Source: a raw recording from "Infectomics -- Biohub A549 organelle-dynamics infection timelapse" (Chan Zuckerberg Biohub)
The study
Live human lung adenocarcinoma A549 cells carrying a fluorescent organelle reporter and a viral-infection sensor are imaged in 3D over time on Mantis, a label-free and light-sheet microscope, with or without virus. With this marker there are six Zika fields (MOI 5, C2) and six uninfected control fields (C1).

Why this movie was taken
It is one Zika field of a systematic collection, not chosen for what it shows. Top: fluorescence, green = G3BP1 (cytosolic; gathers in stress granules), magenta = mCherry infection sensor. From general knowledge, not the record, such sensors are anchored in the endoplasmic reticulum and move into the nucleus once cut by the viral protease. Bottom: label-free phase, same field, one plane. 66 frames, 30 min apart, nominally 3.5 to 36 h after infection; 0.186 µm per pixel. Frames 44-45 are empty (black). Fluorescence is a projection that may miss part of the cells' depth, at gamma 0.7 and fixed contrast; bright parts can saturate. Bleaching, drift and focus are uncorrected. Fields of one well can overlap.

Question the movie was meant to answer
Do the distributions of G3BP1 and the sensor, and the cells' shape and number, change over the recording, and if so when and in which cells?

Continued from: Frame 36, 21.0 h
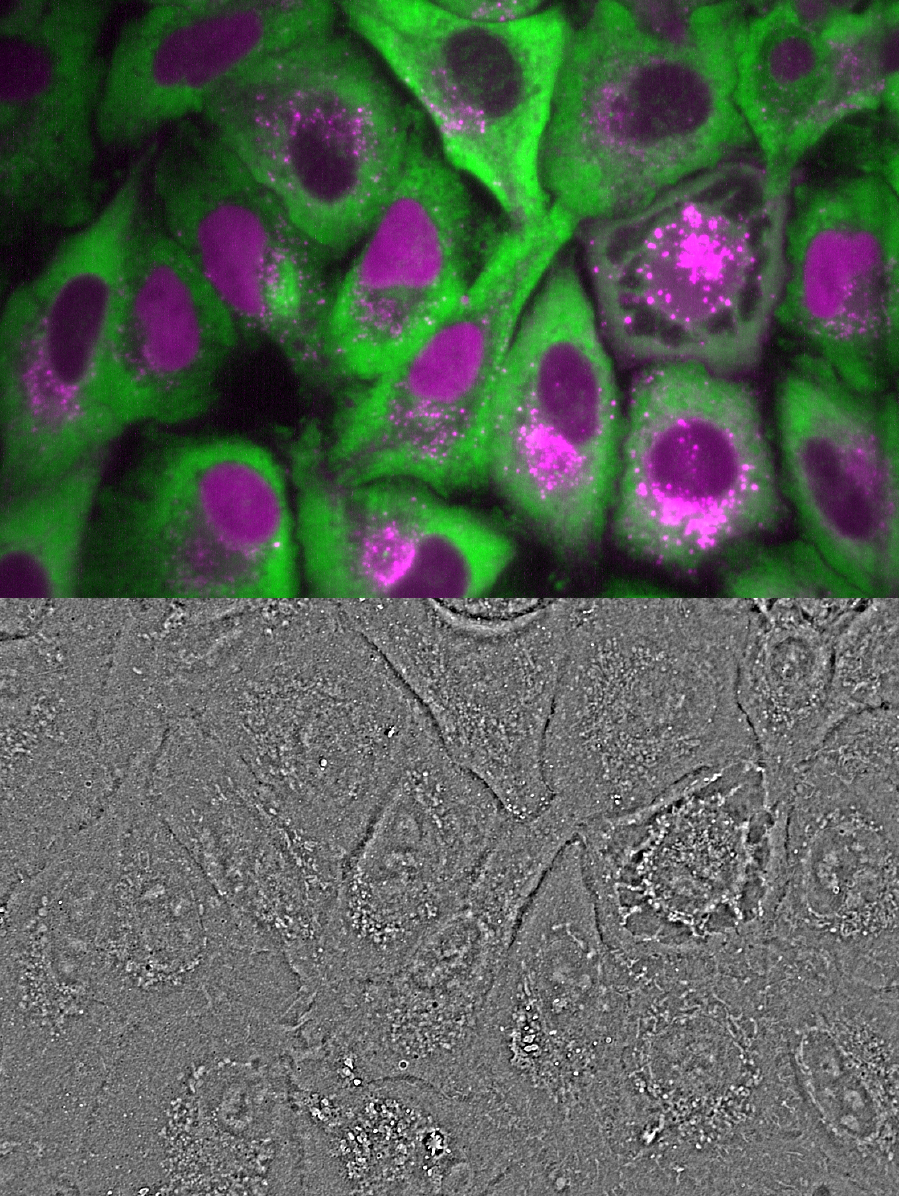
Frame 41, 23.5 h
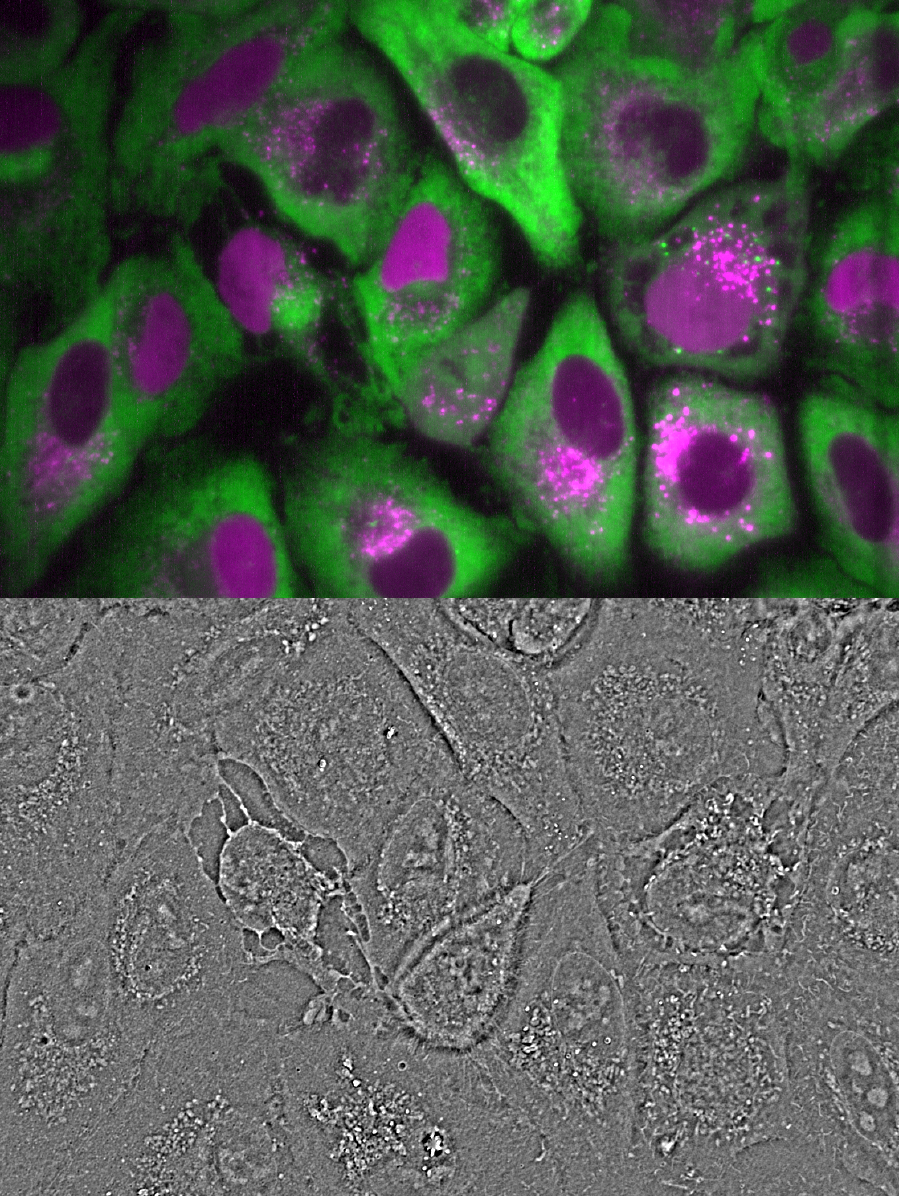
Vacuolation now affects a second cell with strong nuclear sensor, strengthening its link to infection. The broad left cell's daughter with the G3BP1 patch develops blister-like cavities from 22.0 h; by 23.5 h large G3BP1-free spaces separated by thin strands surround its shrunken cell body, while nuclear sensor and the patch persist. Viral ER remodelling or failed water balance could produce this.

The large square cell changes further. Its nuclear sensor regains about three quarters of its 19.5 h level by 22.5 h as its vacuoles become less prominent, then dims again, while its nuclear outline grows by nearly half and its cytosolic G3BP1 drops to about half. A swelling, partly leaky nucleus fits this better than recovery. Bright G3BP1 dots appear there at 22.5 h and persist, the first candidate stress granules. In other A549 cells, double-stranded RNA instead activates RNase L and builds RNase L-dependent G3BP1 bodies (PMC10830107), so these are equally plausible, as is protein aggregation in an injured cell.

The lower elongated central cell loses nuclear sensor abruptly by 23.0 h, then retracts into a smooth teardrop with retraction fibres and diffuse sensor. This repeats the mitotic sequence at 16.0–16.5 h, so envelope breakdown is likelier than death, pending division.

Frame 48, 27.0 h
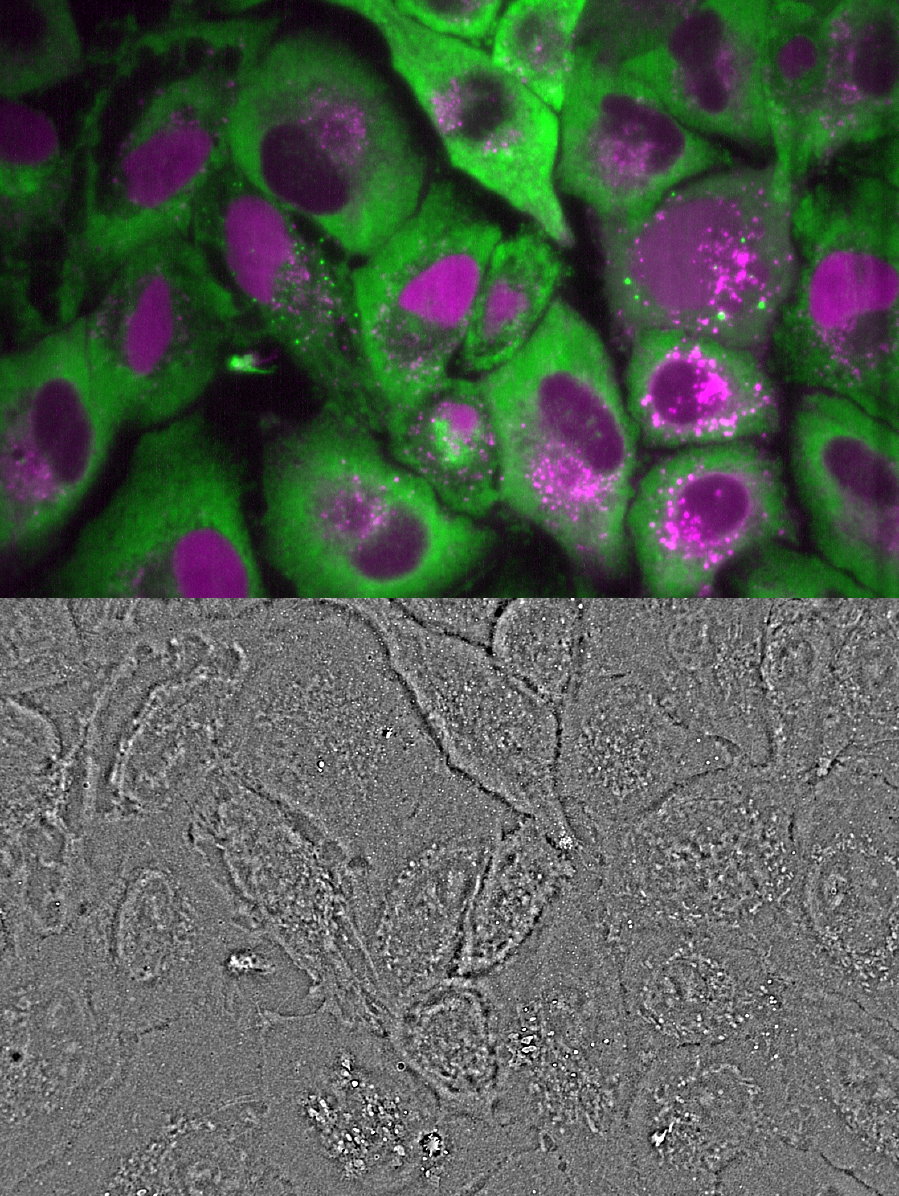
Vacuoles close in both injured cells, so vacuolation here is not a committed death step, but the two recover unequally. The broad left cell's daughter loses its cavities by 26.0 h and spreads into an elongated cell, as expected if water balance or membrane traffic recovers; its G3BP1 patch shrinks from 24.5 h, leaving small dots. The square cell's cavities also close by 26.0 h, but its nucleus stays swollen, roughly half as large again as before injury, sensor spreads into its cytoplasm, cytosolic G3BP1 stays low and its bright dots persist, mostly separate from sensor puncta. A third sensor-positive cell, the upper-left one with the formerly lobed nucleus, was intact at 24.5 h and has wide cavities beside its nucleus by 26.0 h.

The teardrop cell divides at 24.5 h, confirming mitosis. By 26.0 h both daughters' nuclei have regained sensor, probably by re-import, and the lower one has a G3BP1 patch beside its nucleus. This repeats the post-division pattern in the broad left lineage, perhaps G3BP1 gathering at viral replication sites, where it has been found in Zika-infected liver cells (PMC6613768).

Two cells whose nuclei are still at baseline, the puncta-rich one and one at upper right, also divide; their daughters' nuclei do not brighten, so nuclear re-formation alone does not explain strong sensor signal.

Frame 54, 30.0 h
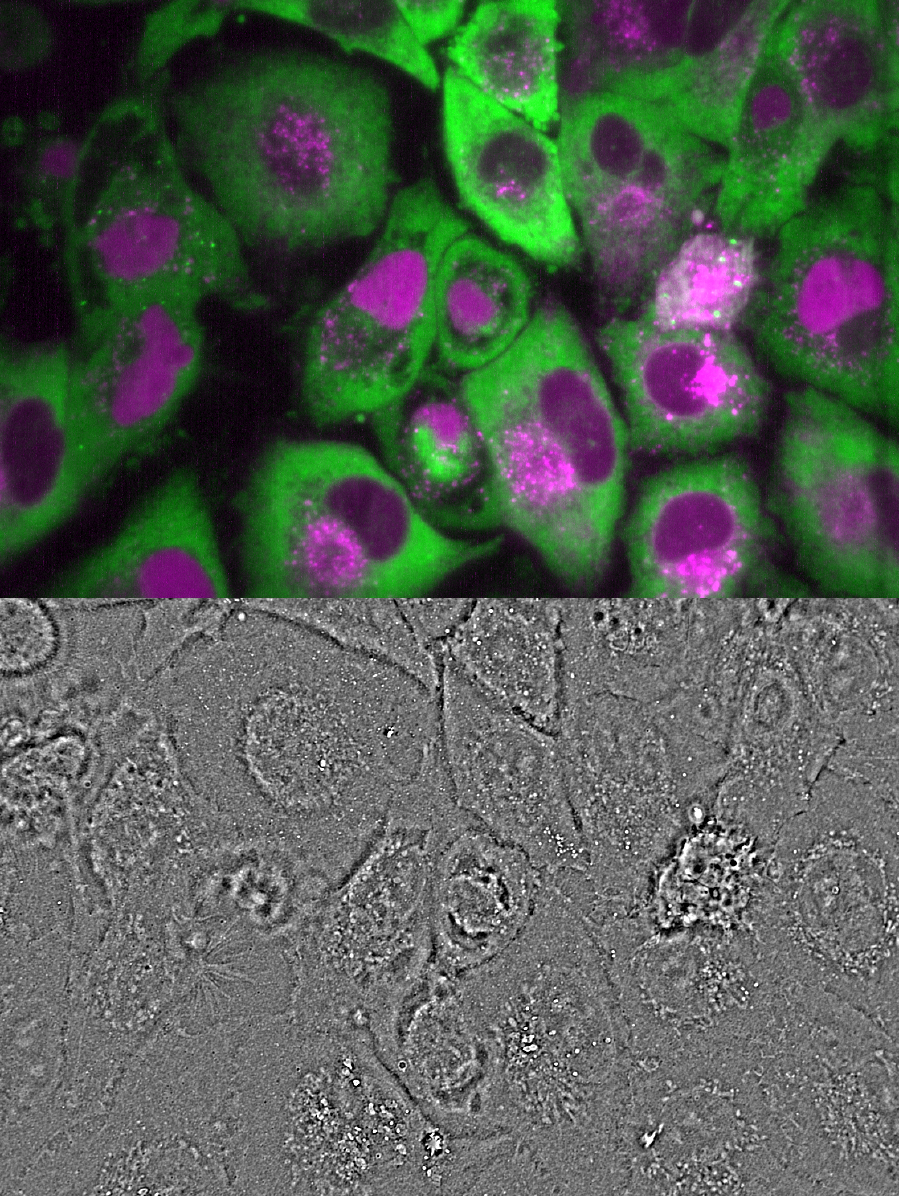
Cells with strong nuclear sensor are now being lost, after a delay. The broad left cell's daughter, which had closed its cavities and spread, collapses between 27.5 and 28.0 h into a rough, blebbed mass. It then shrinks to a small oval without dividing or respreading and is a blurred remnant by 30.0 h, so death is far likelier than mitosis. The large square cell follows: between 29.5 and 30.0 h it shrinks abruptly, its already blurred nuclear boundary disappears, and G3BP1 and sensor brighten together as its contents concentrate. A cell at the left edge also breaks into blebbed fragments by 30.0 h, although its nuclear sensor was only weak, so loss is not confined to strong-sensor cells. The fast, blebbing contraction resembles apoptosis, but no death marker confirms this. Closing the cavities did not save these cells; vacuolation probably marks injury that cells survive for hours.

Both daughters of the lower elongated cell now hold large G3BP1-free cavities around nuclei that keep their sensor; the lower one retains its G3BP1 patch. In the upper-left cell the cavities narrow while small G3BP1 dots appear from about 28.5–29.0 h.

By contrast, the G3BP1-rich upper cell with a dark nucleus divides at 27.5 h and respreads normally. One upper-right daughter shows two unequal nuclei by 27.5 h, probably from uneven chromosome segregation.

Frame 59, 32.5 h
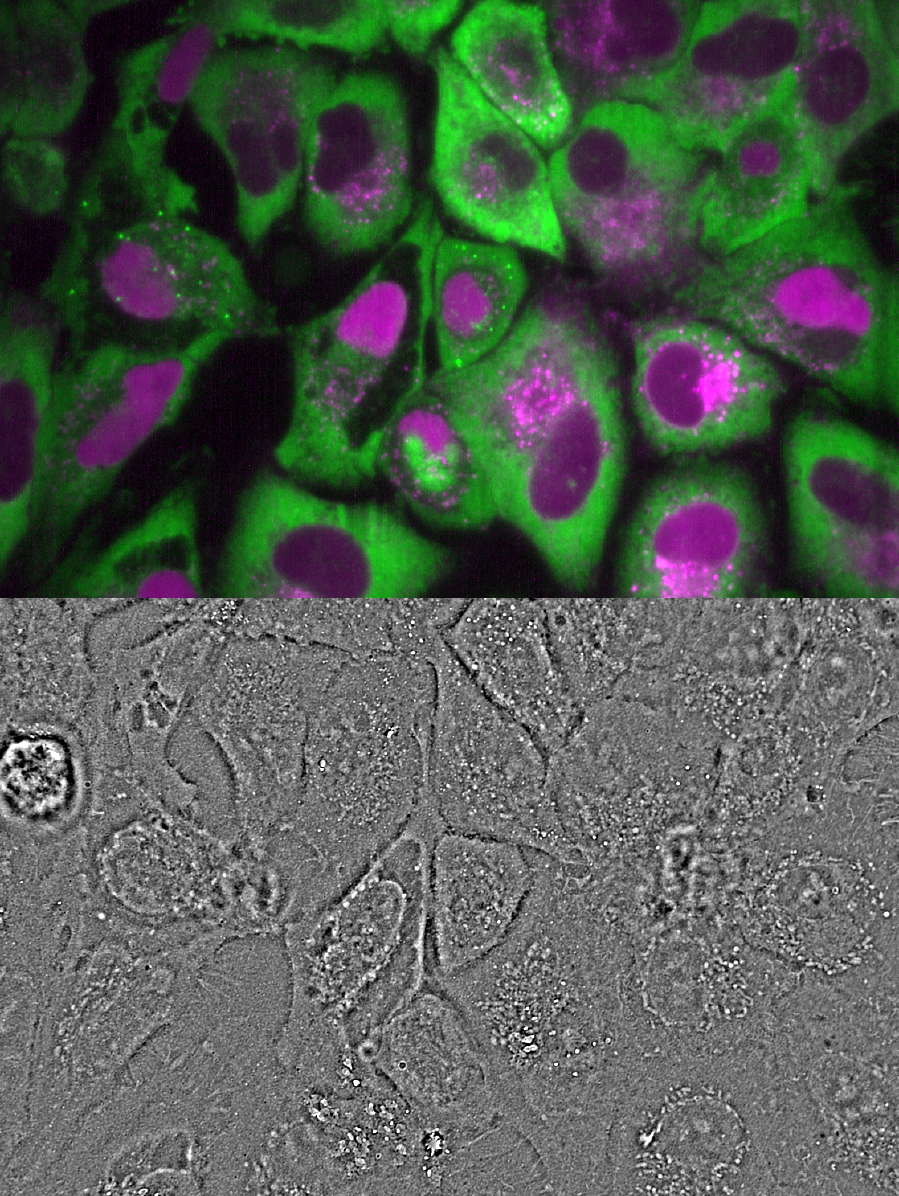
Sensor-positive cells keep cycling through injury while sensor-dark neighbours proliferate. The large square cell, contracted at 30.0 h, loses most G3BP1 and sensor by 31.0 h although its body persists in phase. Its membrane has probably ruptured, letting soluble protein escape, like the secondary necrosis that follows apoptosis in cultures without phagocytes.

The upper daughter of the lower elongated cell closes its cavities by about 31.5 h, then by 32.0 h scatters small bright G3BP1 dots through its cytoplasm; the upper-left cell likewise gains dots as its cavities close. The square cell also gained dots as its vacuoles receded, so swelling, ER stress or delayed sensing of viral RNA may trigger stress granules or RNase L-dependent bodies; aggregation remains possible. The dotted daughter's sister also closes its cavities and keeps the perinuclear G3BP1 patch.

Two more sensor-positive cells vacuolate. In the upper elongated cell, G3BP1-free spaces open along its edge from about 30.0 h and leave a thin cytoplasmic rim, while nuclear sensor stays strong. The cell left of lower centre, now at the bottom edge, opens cavities at 32.0 h.

The large upper-left cell with a dark nucleus rounds at 31.0 h, divides by 31.5 h and respreads into two dark-nucleus daughters by 32.0 h, further linking injury to sensor activation.

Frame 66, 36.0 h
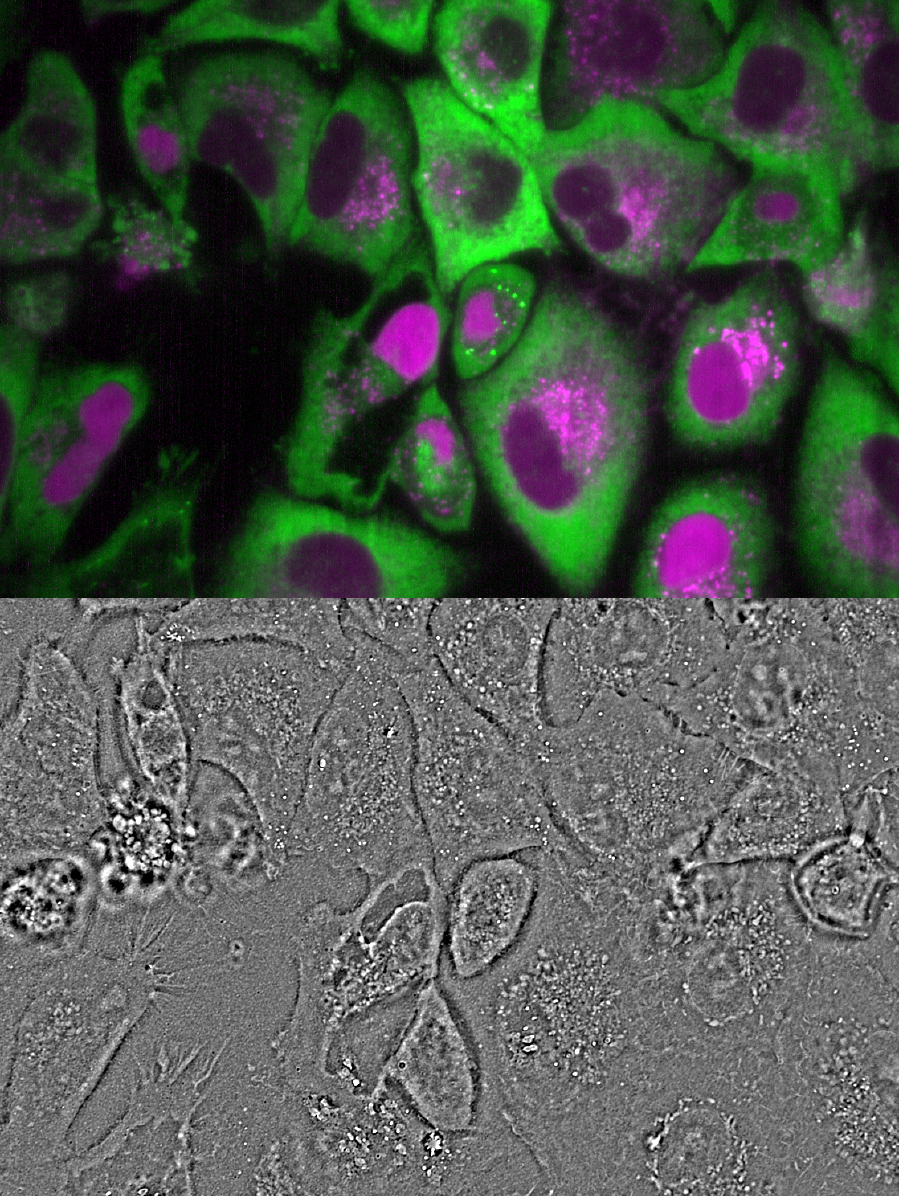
Two more cells with strong nuclear sensor collapse, extending the delayed, infection-linked injury. The cell near the right edge is still spread at 34.0 h and a blebbed, fragmented mass by 34.5 h, so its collapse takes at most 30 minutes; it then loses its blebs and dims. The left cell with scattered G3BP1 dots gains a G3BP1 patch beside its nucleus from 33.5 h, blebs and rounds at 35.5 h, and is a detached-looking mass by 36.0 h. The speed fits apoptotic contraction, though lytic death remains possible.

In the upper daughter of the lower elongated cell, G3BP1 dots fade from 33.0 to 34.0 h, then return brighter by 34.5 h as the cell compacts. Dots stay visible in the left cell meanwhile, so focus alone explains this poorly; the reversal favours a dynamic condensate, stress granule or RNase L-dependent body, over permanent aggregates. Its sister keeps its patch, while the upper elongated cell's cavity enlarges around an intact nucleus and the lower-left cell is reduced to a rim around its cavity.

Two puncta-rich cells at lower right gain nuclear sensor gradually without dividing, the lower from about 30 h and the upper from about 32 h, ending at roughly 2.7 and 1.8 times baseline. This probably reflects later or slower infection; their earlier baseline nuclei therefore did not establish that they were uninfected.

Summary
These A549 cells carry two readouts: an infection sensor, whose mCherry probably enters the nucleus once viral protease cuts it, and cytosolic G3BP1, which can condense when translation stalls. From 3.5 to about 12 h both stay near baseline while cells divide repeatedly, rounding up, losing their nuclear boundary and respreading within an hour or two.

Nuclear sensor rises in some cells from about 12.5–13.5 h, is clear by 15 h and spreads to others later, including two lower-right cells from 30–32 h. Some sensor-positive cells still divide (16–17.5 h, 23–24.5 h). Injury follows: G3BP1-free cavities open in the large square cell at 20–20.5 h and in at least six others from 22 h, and can close within hours. G3BP1 patches or dots form in a minority. Several sensor-positive cells then collapse (27.5–28, 30, 34–36 h), as does one left-edge cell with weak sensor (30 h), while many sensor-dark neighbours stay spread or divide. This fits asynchronous infection ending in delayed death.

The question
Largely answered. The sensor moves from mostly perinuclear puncta (3.5, 6, 11 h) to bright nuclei in a subset of cells (from 15 h, plain at 21 and 36 h). G3BP1 stays diffuse in most cells; a patch appears at about 19 h and dots from 22.5 h, in sensor-positive cells, with clear dots at 36 h. Shape changes through cavities (21, 23.5, 26, 36 h) and blebbed collapse (28, 30, 34.5–36 h). In two uninfected fields, nuclear sensor measured at the start and end stays at baseline, and sampled frames to 36 h show dividing cells but no comparable cavities or clear rise in G3BP1 dots; a second Zika field shows bright nuclei, cavities and dots again. This ties the changes to the virus-treated well, but there is one well per condition, and a stain for virus is needed to assign infection cell by cell. Divisions add cells and deaths remove them, but drift, cells crossing the edges and the lack of a count prevent a net number. The empty frames hide about an hour near 25 h.

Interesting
First, vacuolation reverses before death. The square cell and a daughter of the broad left cell closed their cavities by 26 h, and the upper-left cell by about 32 h; all later collapsed. Closure is not full recovery: the square cell's nucleus stayed swollen and its cytosolic G3BP1 stayed at about half. I am confident of the sequence, not of the mechanism; ER, endosome and membrane markers with a caspase reporter, with and without caspase inhibition, would test it.

Second, G3BP1 takes two forms: perinuclear patches, appearing in one daughter after division in both followed lineages and later in a cell not seen to divide, and scattered dots that in one cell faded and returned. Patches may mark replication sites, where G3BP1 has been found (PMC6613768). Dots may be stress granules or the RNase L-dependent G3BP1 bodies that A549 cells make in response to double-stranded RNA (PMC10830107). Confidence is low to moderate; double-stranded RNA, NS3 and eIF3 or poly(A) staining, plus cycloheximide and RNase L knockout, would separate these from aggregates.

Third, sensor-positive cells divide and their daughters' nuclei refill to the earlier level within 0.5–1.5 h, suggesting infection permits mitosis and passes on cleaved sensor, perhaps with virus. I am fairly sure about refilling, less about inheritance; chromatin labelling, photoconvertible sensor and protease inhibition would test it.

